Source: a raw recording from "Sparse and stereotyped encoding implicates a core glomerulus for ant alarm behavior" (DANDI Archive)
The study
The authors image odour-evoked calcium signals in the antennal lobe, the brain's first smell centre, of living clonal raider ants (Ooceraea biroi). They ask how alarm pheromones are represented across its glomeruli and how alike this is between individuals.

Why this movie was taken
It is one of many recordings in which ants receive an alarm pheromone, a general odorant or paraffin oil (negative control); nobody chose it for what it shows. This worker, 91-98 days into adulthood, received 3% 6-methyl-5-hepten-2-one, an alarm pheromone, from 2.3 to 7.3 s. Its olfactory sensory neurons express GCaMP6s (ObirOrco-QF2, 15xQUAS-GCaMP6s), which brightens as calcium rises. Two-photon imaging of the right lobe; up is lateral and right anterior, but the picture may be rotated or mirrored. Left panel: fluorescence, dim planes brightened. Right panel: rise over the first two volumes, black 0% or less, white +150%; falls are not shown. Each frame is a maximum projection of 8 of 33 planes (35-140 µm deep, 15 µm apart), so depth is lost. 40 frames, about 1.2 s apart, 0 to 47.18 s; 0.385 µm per pixel. Sideways shifts were cancelled per plane, but depth drift and bleaching were not; movement can cause speckle, patches or bright edges at right.

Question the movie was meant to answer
Does calcium in this lobe change around the odour, and if so where, when and for how long?

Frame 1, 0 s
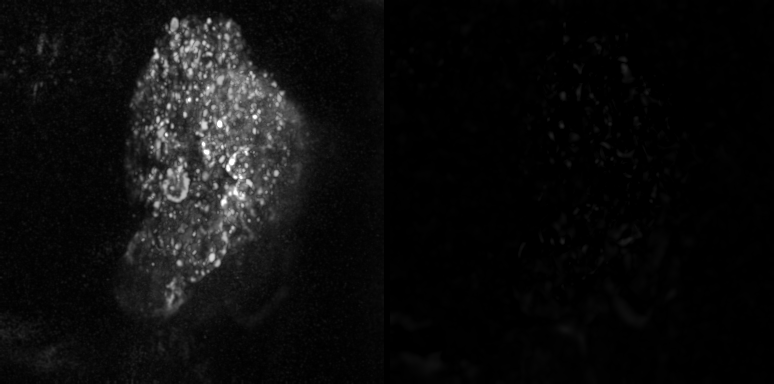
The antennal lobe is at rest, about two seconds before the odour arrives. What glows here is GCaMP6s in the axons of olfactory sensory neurons, whose cell bodies sit out in the antenna. Each neuron normally uses one odorant receptor together with the co-receptor Orco, and neurons sharing a receptor are thought to converge on the same glomerulus, a ball of synapses where they contact projection neurons and local interneurons. Clonal raider ants have around 500 glomeruli, so an odour's identity can be carried by which of them light up. When a ligand opens the receptor-Orco channels, the axons fire, calcium enters their terminals and GCaMP6s brightens.

The experiment asks which glomeruli 6-methyl-5-hepten-2-one, a volatile alarm pheromone, recruits, and for how long. The sensory axons fill a lobed neuropil studded with bright puncta, probably swollen terminals or local accumulations of sensor; this resting brightness reflects expression and axon density as much as calcium. Individual glomerular borders are hard to see because several depths are merged.

The change map is almost empty, with only faint scattered specks. No glomerulus-sized patch is active, though this volume helps define the baseline, so near-zero change is expected.

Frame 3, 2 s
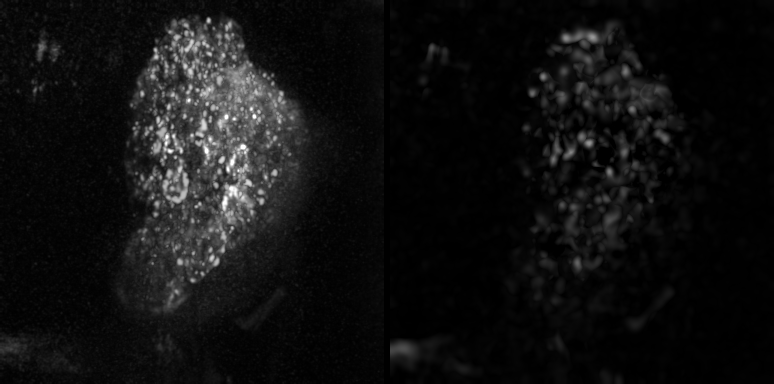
The pheromone has only just been switched on, and the lobe shows no clear sensory response yet. What changed is probably the brain's position: faint increases appear all across the lobe as small specks, with a brighter rim at its lateral edge, and structures outside the lobe change too, including the rod-like one beside it and tissue beyond its medial end. Sensory axon activity would not be expected to brighten those outside structures together with the lobe. The resting puncta are also rearranged, some fading while others come into view, as happens when tissue shifts in depth. Ants' brains can be moved by muscle contractions or haemolymph pumping. The odour is not needed to start this: the puncta and the rod-like structure were already changing between 0 and 1 s, before it arrived, so the baseline itself spans two slightly different positions.

A weak, early calcium rise could be hidden among the specks, particularly as odour must still reach the antennae and GCaMP6s takes time to brighten. A true response should form a compact, glomerulus-sized patch that stays in place over successive volumes, and none is evident so far.

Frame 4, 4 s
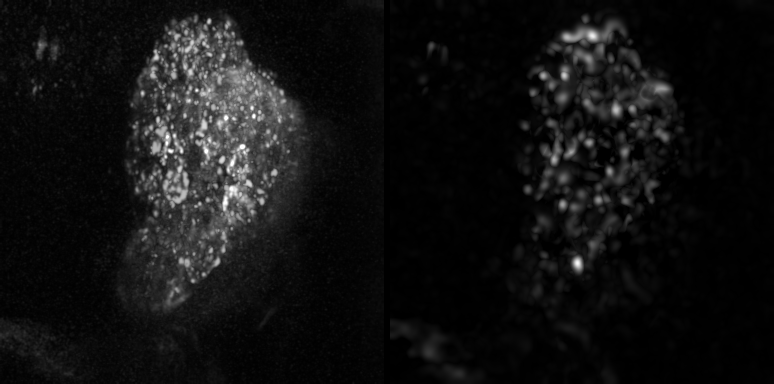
The odour has now been on for little more than a second, and the sensory axons still show no response that can be separated from brain movement. Increases seen at 2 s have mostly strengthened in place: the lateral rim, an anterior edge patch and many specks are brighter. The brain is probably still shifting in depth, because the rod-like structure beside the lobe has almost vanished, the ring of puncta within the lobe has changed shape, and tissue beyond the medial end has moved too. None of this requires axons to fire.

The best candidate for a real calcium rise is one compact spot in the far medial part of the lobe, now the brightest there. It was already faintly raised at 2 s, so it may have begun before odour reached the antennae, or be a bright punctum drifting into a sampled plane. If pheromone-sensitive axons are driving it, it should hold its place and outlast the surrounding speckle.

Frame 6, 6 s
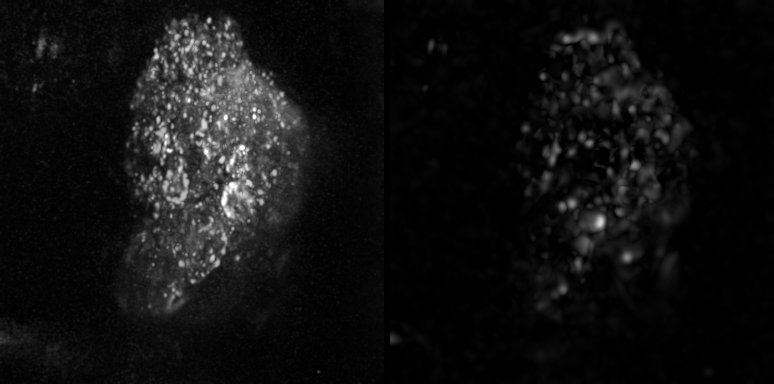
A few sensory axon terminals may now be responding, but the brain has shifted again at the same time, so this remains tentative. Between 5 and 6 s, late in the odour pulse, a compact rounded patch appears in the medial half of the lobe, with a dimmer one beside it. Together they look more like glomeruli than the scattered specks do. A smaller spot on the edge of a central loop of bright puncta also nearly doubles its rise while most specks fade. If real, these could reflect calcium entering terminals whose receptors detect the ketone; a delay of over two seconds could combine odour delivery, receptor activation and GCaMP6s rise time.

The far-medial spot proposed at 4 s falls to less than half its rise by 6 s, so it was probably movement rather than a sustained response. The lateral rim, many specks and tissue beyond the medial end also fade, while faint structure emerges along the anterior margin. An isolated punctum comes into view just outside the lobe in the same volume as the new patch, as expected if depth changed. The patch and the loop's spot must persist once the brain settles to count as odour-driven.

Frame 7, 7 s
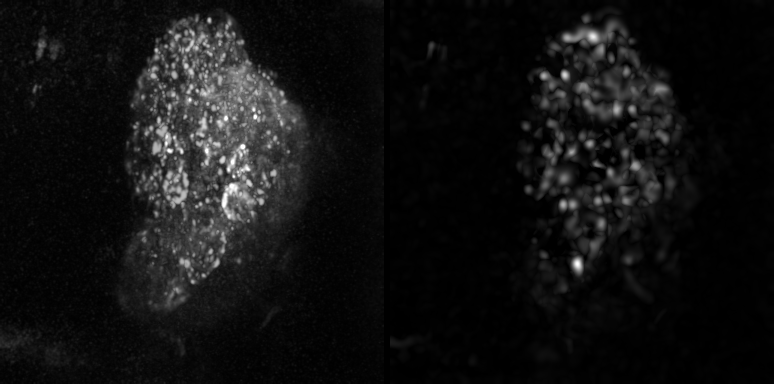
The sensory axons still give no response that can be separated from movement, although the five-second odour pulse is almost over. The medial patch that looked glomerular at 6 s has not held: it has lost over half its signal, leaving a dim, broken ring with a darker centre. That weakens the idea of sustained calcium entry there, although a brief or movement-masked response remains possible. The small spot on the central loop does hold and is slightly stronger, so it is now the better-timed candidate.

The brain has probably shifted in depth again. The far-medial spot of 4 and 5 s is back at the same site, within about half a micrometre, and the lateral rim and specks across much of the lobe strengthen with it. The posterior ring of puncta looks filled in, under a diffuse, rounded increase that was there at 4 and 5 s but faded at 6 s. Parts so far apart dimming and recovering in the same volumes fit one axial shift better than separate calcium events, although terminals within the ring could still be gaining calcium.

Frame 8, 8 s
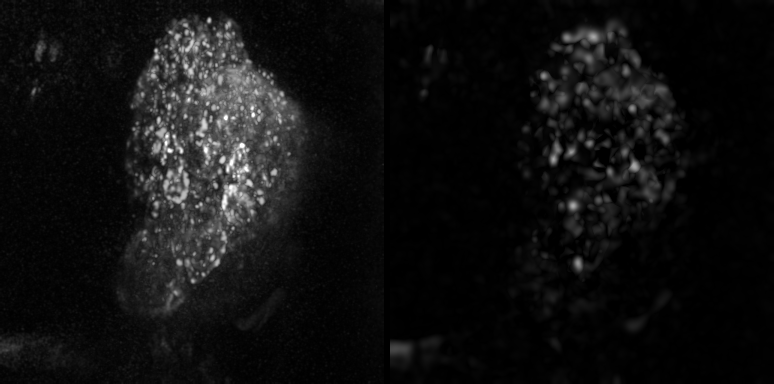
The odour has just ended, and the sensory axons still show no response that can be separated from brain movement. The diffuse increase over the posterior ring of puncta has vanished within about a second and the ring's centre is open again, so the filled-in look at 7 s was probably a different slice through the same structure. GCaMP6s calcium signals usually fade more gradually, although a brief response cannot be excluded.

The brain is probably still moving in depth: the lateral rim and many specks dim, while tissue beyond the medial end and a curved structure outside the lobe come further into view. The far-medial spot stays in place but weakens, and one of a neighbouring pair of spots remains bright as its partner fades, which fits individual puncta better than a whole glomerulus.

The central loop's spot behaves differently: it strengthens while its surroundings dim and is now among the brightest points in the lobe. Its steady climb since 6 s is what slow calcium entry would look like, but a bright terminal edging into a sampled plane could do the same. A faint, smooth anterolateral increase also persists and is equally ambiguous.

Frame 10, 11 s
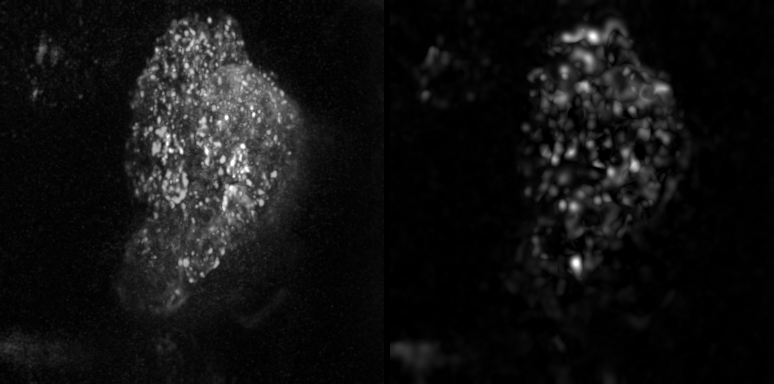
The sensory axons still show no clear odour response more than three seconds after the pulse ended, although an evoked rise could still be near its peak: in another recording from this ant, a glomerulus answering 4-methyl-3-hexanol stayed near its maximum until about 12 s. Here the rise is instead spread over many separate specks and the lateral rim. The curved structure outside the lobe sharpens at 10 s and fades again by 11 s, and an elongated patch near the medial tip comes and goes with it. Such shared changes fit continued brain movement in depth better than firing by one set of receptor neurons.

The far-medial spot has been at the same site since 4 s and is now the brightest again, but it dipped at 6 and 8 s together with distant parts of the lobe and coincides with a bright punctum. That punctum has probably moved in and out of a sampled plane. The central loop's spot has kept rising in every volume since 6 s, so it is the candidate that best fits the odour's timing, although it is smaller than a glomerulus. The anterolateral increase has resolved into curved edges around darker centres, as a change of sampled depth could produce.

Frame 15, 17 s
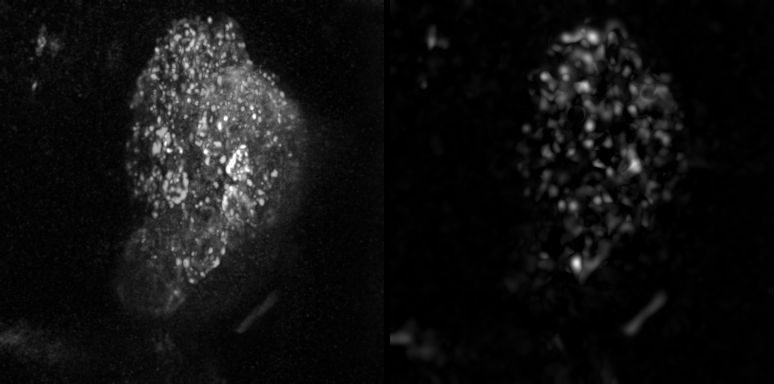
The sensory axons still show no clear odour response, and the lobe seems to hold a displaced position, with a fresh shift at the end. The one progressive change is at the central loop of bright puncta: the spot on its edge climbs to a rise of roughly 120% at 12 s and then stops climbing, and the whole loop has become about a fifth brighter, relative to the lobe, than before the odour. Receptor-driven calcium entry could do this. So could slow drift that brings more of the loop into a sampled plane, because its outline also becomes clearer. Lack of decay does not yet separate these: in another recording from this ant, a response to 4-methyl-3-hexanol took until about 24 s to fall to half of the displayed range.

Most specks, the lateral rim and the far-medial spot stay in place until 16 s, and a hooked increase brightens beneath the rim at 15-16 s. The anterolateral increase fills in at 12-13 s, regains a darker centre by 16 s and largely disappears by 17 s. Its abrupt loss coincides with the rod-like structure outside the lobe reappearing sharply, so a change in sampled depth is more likely than calcium clearance.

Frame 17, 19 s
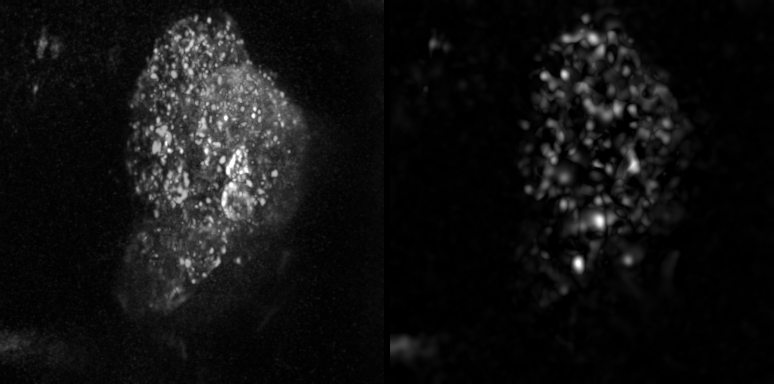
The sensory axons still show no convincing odour response. About 12 seconds after the pulse, the brain has probably moved to another depth. At 19 s a compact bright patch with a dimmer neighbour appears abruptly in the medial half of the lobe, at the site of the 6 s patch, and the isolated punctum just outside the lobe comes back in the same volume, as it did then. A faint rounded increase again lies over the posterior ring of puncta, whose centre looks more filled, as at 7 s. Their joint return without odour weakens the case that the pheromone caused them, although spontaneous or delayed calcium entry remains possible.

Movement explains more of what changes together: the rod-like structure outside the lobe fades almost completely by 19 s, while a second loop of puncta comes into clear outline inside the lobe. The far-medial spot dims strongly at 18 s and rebounds a second later. That is easier to explain by a punctum leaving and re-entering the sampled planes than by one prolonged calcium rise.

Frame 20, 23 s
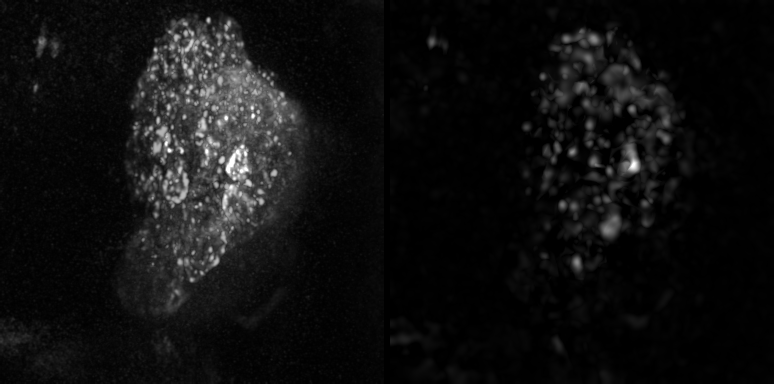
The sensory axons show no odour-like response here either; about 16 seconds after the pulse, the brain has probably moved in depth again. The medial patch that appeared at 19 s loses about half its brightness by 21 s and partly recovers at 22 s, and at 23 s a rounder patch lies a few micrometres away. One active glomerulus should keep its place, so different structures are probably entering the sampled planes.

The largest shift falls at 22-23 s: the second loop of puncta loses its outline, the first ring opens again, many lateral specks and the far-medial spot dim, and the curved structure outside the lobe becomes clearer. A smooth anterolateral increase re-emerges near where one was lost at 17 s, which supports a depth-dependent origin.

The steadiest signal is the spot on the edge of the central loop, which stays near the level it reached at 12 s and barely changes when the far-medial spot halves. That makes it the hardest signal to explain by these quick shifts, so slow calcium entry is possible. Its match to a bright edge also allows a terminal that drifted into a sampled plane and stayed there.

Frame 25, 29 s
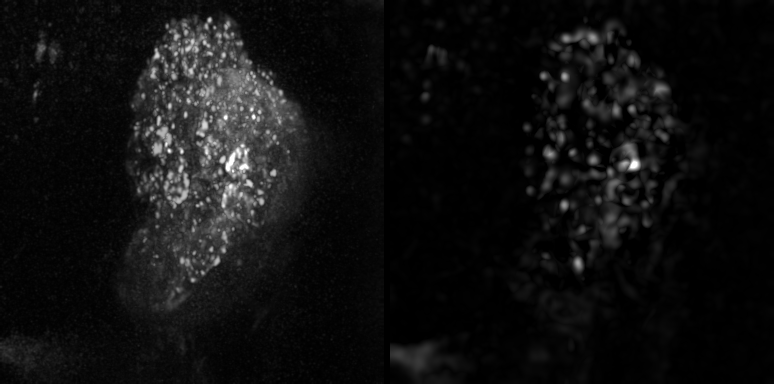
The sensory axons still give no recognisable odour response about 22 seconds after the pulse, while the brain seems to rock back and forth in depth. An elongated structure outside the lobe fades, returns sharply at 28 s and is almost gone a second later. The far-medial spot breaks into faint streaks at 28 s and recovers at 29 s, too abruptly for one simple calcium decay.

The rounder medial patch deserves more weight than I gave it: it stays at about the same site from 23 to 27 s. However, it gains a neighbour, turns ring-like, stretches and finally dissolves, so changing slices through neuropil remain likelier than one glomerulus filling with calcium. The smooth anterolateral increase likewise holds until 27 s, then fades.

The central loop's spot dims at 28 s and rebounds with an arc along the loop's edge, which favours displacement of bright terminals, although slow calcium entry cannot be excluded.

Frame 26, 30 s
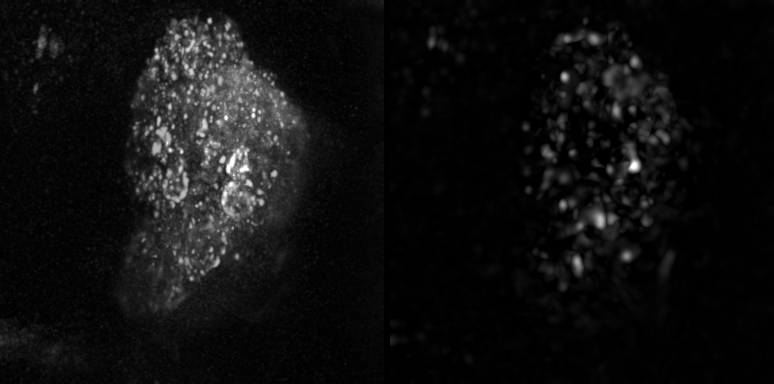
The sensory axons still show no odour-like response, nearly 23 seconds after the pulse; the brain has most likely slipped to another depth within about a second. A compact bright patch with a dimmer neighbour appears abruptly in the medial half of the lobe, within about a micrometre of those at 6 and 19 s, and the isolated punctum outside the lobe returns with it for the third time. Only the first appearance coincided with the pheromone, so repeated passage of the same tissue through the sampled planes fits better than odour-driven firing, although spontaneous calcium entry remains possible.

Other parts of the lobe change at the same time. The lower ring of puncta regains a clear outline and open centre, the smooth anterolateral increase returns, and the rise in tissue beyond the medial end almost disappears. The arc along the central loop's edge shrinks to a spot with a short tail, while that spot and the far-medial one hold their places, as displaced bright terminals would.

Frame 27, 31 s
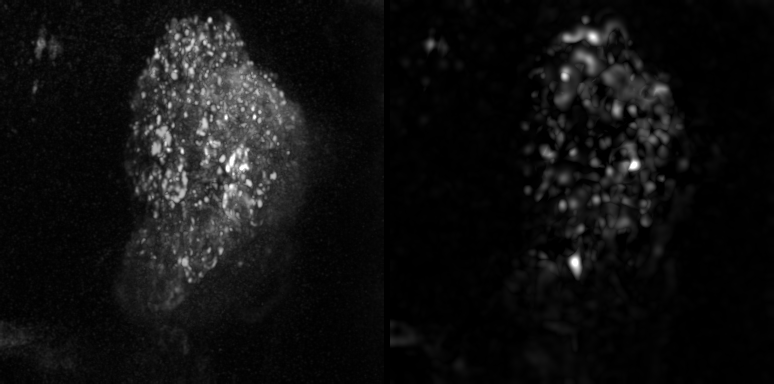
The sensory axons show no odour-like response nearly 24 seconds after the pulse; the brain has probably slipped in depth again. The medial patch that returned at 30 s is gone about a second later, faster than GCaMP6s signals usually decay. Over the same interval the lower ring of puncta breaks into streaks, the outline of the central loop fragments, and a rounded outline becomes clearer near the medial tip. One axial shift would explain these changes together.

Smooth, hooked increases return in the lateral lobe as the lateral rim strengthens, as they did at 15-16 s. They approach glomerular size, so spontaneous calcium entry is possible, but their curved shapes and their pairing with the rim fit the edges of displaced neuropil better. The far-medial spot brightens sharply along with the punctum beneath it, probably because that punctum is better sampled. The central loop's spot and the smooth anterolateral increase hold their places, so not every depth is equally affected.

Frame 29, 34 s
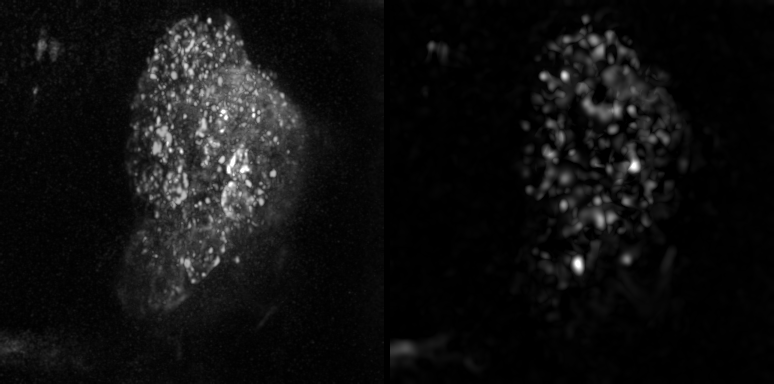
The sensory axons still show no odour-like response more than 26 seconds after the pulse, and the brain has probably moved in depth again, mostly by 33 s. The hooked lateral increases fade or break up within about a second as the lateral rim splits into specks, so they were probably edges of displaced neuropil, although brief spontaneous calcium entry remains possible. A V-shaped structure outside the lobe appears at 33 s and is reduced to a short rod by 34 s, while the lower ring of puncta regains its outline.

A crescent around a dark centre strengthens in the lateral half, at a site where a similar one was visible at 19-22 s. It is roughly glomerulus-sized, so late calcium entry is conceivable, but its hollow form and its return during this shift favour displacement. The medial patch also rebuilds at its site of 6, 19 and 30 s, again together with the isolated punctum outside the lobe. The far-medial spot, the central loop's spot and the smooth anterolateral increase stay in place.

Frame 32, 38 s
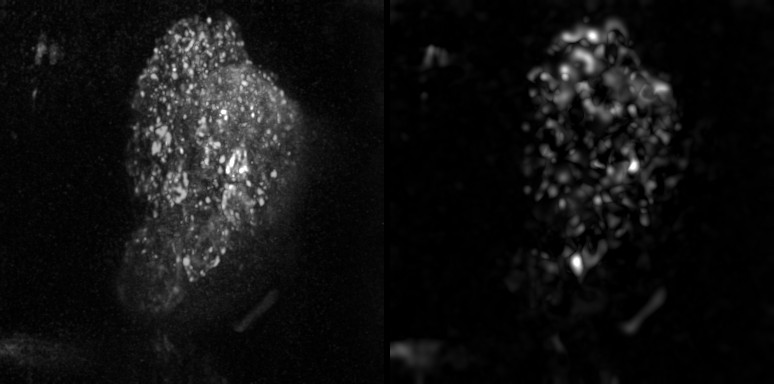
The sensory axons still show no odour-like response about 30 seconds after the pulse, and the brain is probably still moving in depth. The lateral rim strengthens at 35 s, and a hooked increase fills in beneath it at 36-38 s, much like those at 31 s. Spontaneous calcium entry could do this, but the repeated pairing of rim and hook favours displaced neuropil.

An anterolateral edge patch brightens at 35 s, dims at 36 s and recovers at 38 s, roughly in step with the rod-like structure outside the lobe, which should not share sensory axon firing. Beside that patch a thin curved outline encloses a dim centre, more like a displaced border than an active glomerulus.

The medial patch breaks up by 36 s and the lower ring of puncta becomes streaky by 38 s, while the crescent persists but thins. The far-medial spot, the central loop's spot and the smooth anterolateral increase hold their places.

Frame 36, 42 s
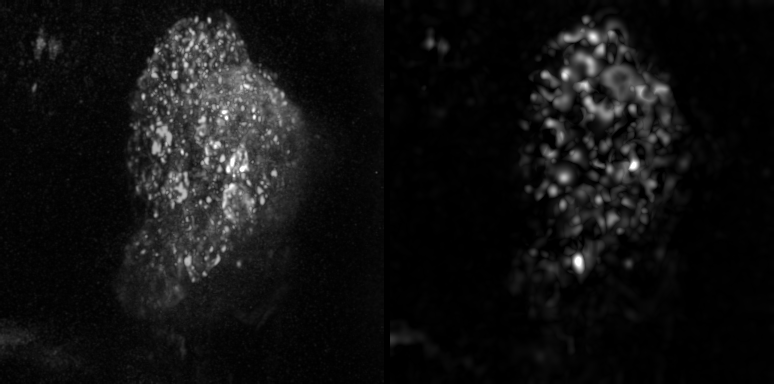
The sensory axons still show no odour-like response nearly 35 seconds after the pulse, and the brain is probably still rocking in depth, with the largest step between 41 and 42 s. The rod-like structure outside the lobe dims at 40 s, returns sharply at 41 s and almost vanishes a second later. At that last step the tissue beyond the medial end fades, the lower ring of puncta opens into a rounded outline, and a branch beside the far-medial spot disappears.

The smooth anterolateral increase becomes a clear ring around a darker centre at 42 s, after wavering between patchy and rounded forms. Late calcium entry around a glomerulus's edge is conceivable, but a different slice through displaced neuropil fits the timing better. The rounded increase over the posterior ring of puncta also brightens abruptly at 42 s. It is roughly glomerulus-sized, so spontaneous activity is conceivable, but it has come and gone at this site since 4 s, usually along with the far-medial spot, which favours changing depth. The hooked lateral increase, the central loop's spot and the far-medial spot hold their places.

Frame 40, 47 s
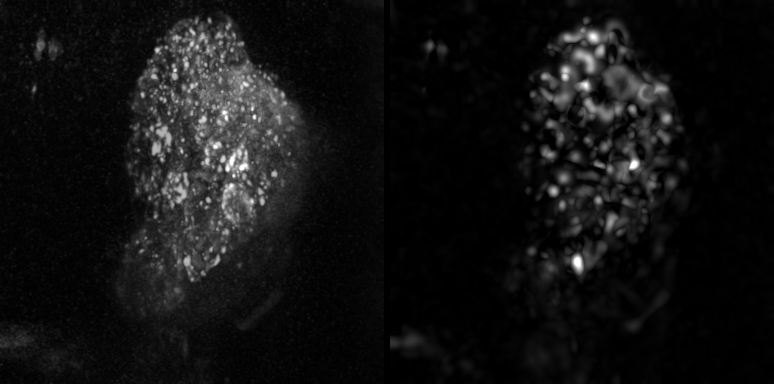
The sensory axons still show no clear odour response as the recording ends, nearly 40 seconds after the pulse, and the brain probably keeps rocking in depth. The rounded posterior increase dims at 44 s, recovers at 45-46 s and dims again at 47 s. The rod-like structure outside the lobe does the opposite: it is sharp at 44 s, nearly absent at 45-46 s and faintly back at 47 s. That alternation suggests the posterior tissue enters and leaves the sampled planes, rather than tracking calcium. The anterolateral ring also fills in and reopens over these volumes.

The hooked lateral increase, the central loop's spot and the far-medial spot hold their places to the end. By this time a response should have decayed: in another recording from this ant, a glomerulus answering 4-methyl-3-hexanol had lost almost nine-tenths of its displayed rise by 47 s. Lasting displacement therefore remains the simplest explanation, even for the central loop's spot, whose onset fitted the odour. Overall, no glomerulus can be assigned an odour-driven rise here, but movement could have hidden a weak or brief one.

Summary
Olfactory sensory neurons send axons from the antenna into glomeruli of the antennal lobe. When an odorant opens receptor-Orco channels, calcium should enter their terminals and GCaMP6s should brighten in compact, stable, glomerulus-sized patches that then decay. The brain is already shifting between 0 and 1 s, before the odour. From about 2 s, increases spread as specks over the lobe while structures outside it also change. A medial patch appears at 6 s and fades by 7 s, and a rounded increase over the posterior ring of puncta comes and goes from 4 s. The patch returns without odour at 19, 30 and 34 s, each time with an isolated punctum outside the lobe. Until 47 s the brain seems to rock between depths. A far-medial spot, clear from 4 s, flickers in place with distant parts of the lobe. A spot on the central loop climbs from 6 to 12 s, then stays high to the end.

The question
The movie does not answer this clearly. The map changes around the odour, but no change can be assigned to calcium, so I can give no responding glomerulus, onset or duration. Early increases are too early and widespread for a selective response, and the 6 s patch is tied to depth by its later returns. The central loop is the best remaining candidate. Its spot climbs from 6 s and the loop as a whole brightens from about 8 s; the same loop also brightens from about 8 s in a repeat trial of this odour in this ant, but dims in a trial with 4-methyl-3-hexanol. However, it never decays, its shape changes, and drift alone moved other structures as much. In that hexanol trial one glomerulus, about 11 µm wide, filled at 6 s, peaked after the pulse and faded over tens of seconds; its approximate position here shows no such rise. Alarm pheromones usually recruit few of the roughly 500 glomeruli (PMC11265976), so movement, merged depths and a two-volume baseline could hide a weak, brief or sparse response.

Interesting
1. Bright puncta form rings around dimmer centres, clearest at 0, 19 and 30 s, and recur in this ant's other trials. Sensory terminals may crowd around glomerular borders, or the sensor may accumulate there. I am fairly sure of the rings, unsure of their cause. Synaptic and membrane markers in fixed brains would test this, as would comparing young and old workers.

2. The most medial part of the lobe looks smoother, with fewer puncta, than the rest. It may receive a different class of sensory axon, express less sensor, or simply lie at another depth. Confidence is low to moderate; single-plane stacks with Orco and synaptic staining could decide.

3. The brain moves repeatedly, starting before the odour, and similar shifts occur in the other recordings compared. Spontaneous muscle activity or haemolymph pumping is therefore likelier than an alarm reaction, although alarm could add to it. I am fairly confident of movement, less of its cause. Paraffin-oil trials, longer baselines, faster imaging and video of the body, with a calcium-insensitive fluorophore, would separate these; the central loop should be followed in all planes.

